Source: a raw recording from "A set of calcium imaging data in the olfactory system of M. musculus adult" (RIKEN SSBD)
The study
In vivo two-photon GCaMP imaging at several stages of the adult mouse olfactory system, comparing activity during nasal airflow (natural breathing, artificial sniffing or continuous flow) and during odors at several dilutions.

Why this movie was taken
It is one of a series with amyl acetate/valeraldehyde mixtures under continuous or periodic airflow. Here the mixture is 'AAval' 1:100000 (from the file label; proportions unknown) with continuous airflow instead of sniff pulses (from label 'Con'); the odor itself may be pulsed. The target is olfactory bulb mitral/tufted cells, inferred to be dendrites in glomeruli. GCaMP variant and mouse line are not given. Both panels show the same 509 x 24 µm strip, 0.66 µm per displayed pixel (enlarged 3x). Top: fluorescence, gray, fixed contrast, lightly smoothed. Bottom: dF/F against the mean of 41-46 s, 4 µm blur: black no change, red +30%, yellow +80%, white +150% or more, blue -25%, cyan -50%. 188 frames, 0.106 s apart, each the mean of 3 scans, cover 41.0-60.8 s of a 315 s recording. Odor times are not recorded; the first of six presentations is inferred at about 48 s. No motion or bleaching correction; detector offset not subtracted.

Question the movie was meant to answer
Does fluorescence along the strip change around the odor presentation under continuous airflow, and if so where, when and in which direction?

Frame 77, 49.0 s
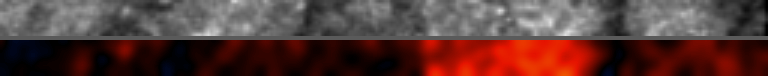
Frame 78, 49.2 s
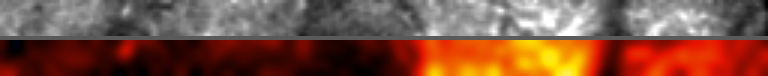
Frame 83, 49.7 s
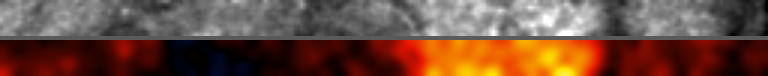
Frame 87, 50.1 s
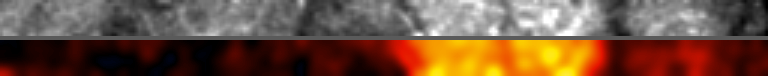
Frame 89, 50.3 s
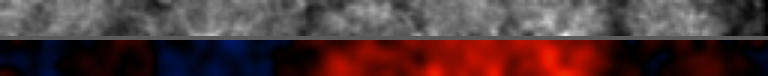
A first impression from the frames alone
Odor response under nominally continuous airflow has two shared peaks about 0.6 s apart. The large glomerulus peaks at 49.3-49.4 s, relaxes to about 50%, and peaks again slightly higher at 49.9 s. The glomerulus across the gap and the fluctuating tuft peak at the same two times, although these tufts kept mostly separate timing before odor and do so again afterwards. Continuous flow should remove sniff pacing, yet the spacing matches the artificial sniff in companion recordings. Either some air or odor pulsing remains, or sustained odor input makes the bulb network (external tufted cells, centrifugal input) oscillate together. Two peaks in one trial cannot establish a rhythm.

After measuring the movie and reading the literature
Two odor peaks without sniffing: probably odor pulses
While air is said to flow steadily through a mouse's nose, one brief smell makes at least two neighboring smell-processing units brighten twice, about 0.65 seconds apart, perhaps because the smell itself arrived in two puffs.

The tests that would settle the cause cannot be run: the record holds no odor, pressure or breathing trace, and no second continuous-airflow movie could be opened. What follows rests on one odor presentation.

The double peak is real, but less widely shared than first reported. The large glomerulus brightens at 49.32 and 49.9 s, dropping between from about +190% to +120%; the glomerulus across the gap does the same at 49.25 and 49.90 s. Of six structures, three dip more deeply than any of 145 odor-free windows: these two and a small bright structure near x 120, whose peaks are only 0.44 s apart. The fluctuating tuft is borderline and fails once possible stray light is subtracted; the gap glomerulus then passes only narrowly. Two other tufts do not pass.

Could the processing make it? Each frame averages three scans, so peak times are good to about 0.1 s, and a much faster rhythm would be strongly blurred; I did not test aliasing on raw scans. The excerpt shows one of six presentations, so repetition is unknown. Color scaling is not responsible: the traces come from the gray panel, with its gamma inverted. Gain change, clipping and in-plane motion do not explain the dip; axial motion was not measured.

What paces it? In both periodic movies, artificial sniffs drive the six structures at 0.6 s, and the odor response has two sniff-locked peaks. Here that rhythm is nearly absent before and after odor, so whatever modulates the response comes with the odor. Two odor puffs near the sniff interval are the simplest account; the task metadata allows a pulsed odor. This is inference, at 65%. Against it, the rises are 0.66 rather than 0.58 s apart, and the estimated drive falls only to 0.42 of its peak, against about 0.21 in the companions. An air pulse confined to odor delivery is a real rival, since the tuft I had used against it proved uninformative. Breathing, or a cycle made by the bulb, is also possible; the last is the only novel reading, at 6%.

The likely source, Iwata, Kiyonari and Imai 2017, is known here only from reference lists and was not read. The nearest paper opened shows mitral/tufted glomerular calcium following odor fluctuations in awake mice, which would make pulse-following ordinary; continuous clean air gives no slow bulb rhythm in rats. Nothing clearly new remains beyond a single unexplained double peak. The odor valve command and the other five presentations would decide it.

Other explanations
(a) Air pulsing or a flow transient only while the odor valve is open, about 15%. For: nothing recorded excludes it. I first held the x 330-385 tuft against it, but its odor-time dip here (0.12) is not far below that in the companions (0.19 and 0.26), and in all three it is within odor-free fluctuation, so that test is weak. (b) Breathing-related drive, central or by leakage, about 10%. For: fits a spacing other than 0.6 s. Against: no shared rhythm before or after odor, though it might gate only odor responses. Untestable without a breathing trace. (c) Bulb oscillation or rebound under steady odor, about 8%. For: incomplete drop in drive, spacing not exactly 0.6 s, some structures not joining. Against: spacing close to the sniff interval, only two cycles. (d) Artefact, about 2%. Gain, clipping and in-plane motion are excluded as causes. Light spread cannot create the large glomerulus's dip but can account for the apparent sharing in the fluctuating tuft. Axial motion was not measured.

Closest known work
Nearest opened: PMC8127944 (passages). Mitral/tufted glomerular calcium follows fluctuating odor concentration, best in the strongest responding glomeruli; it cites Dasgupta et al. 2020 for coupling to pulsed odor. Same: bulb output follows odor dynamics, if the odor was pulsed here. Differs: awake, wide-field, plumes, natural breathing. What would be left as new is only two peaks under nominally continuous airflow, seen once and with unmeasured odor. PMC3027679 (passages; urethane rats): continuous clean airflow produced no slow LFP rhythm in 27 trials; cites Sobel & Tank 1993 for continuous mitral firing. Same: little airflow-paced rhythm without odor. Differs: rat, LFP, no odor in that test. PMC13330860 (abstract, introduction, first results): sniff-aligned 2-8 Hz theta in the human bulb; bears on the network rival. Differs: human LFP. PMC7378796 (passages): sniff-locking visible in GCaMP6f with 75-100 ms lag; the GCaMP variant here is unknown. Iwata et al. 2017: not opened.

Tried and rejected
Rejected: strong continuous 0.6-s air pulsing; uniform gain dip; in-plane motion and duplicate frames; clipping as cause. Withdrawn after rechecking: that light spread cannot explain the fluctuating tuft; that the x 330-385 tuft 'stays flat' (its region trace has a small dip within chance); that this tuft weighs clearly against an odor-time air pulse. The first null compared the best of three centers with single centers; a check uses the best of three on both sides. File 47 was not available. All ten searches returned no paper showing this exact case, which is not proof of absence.

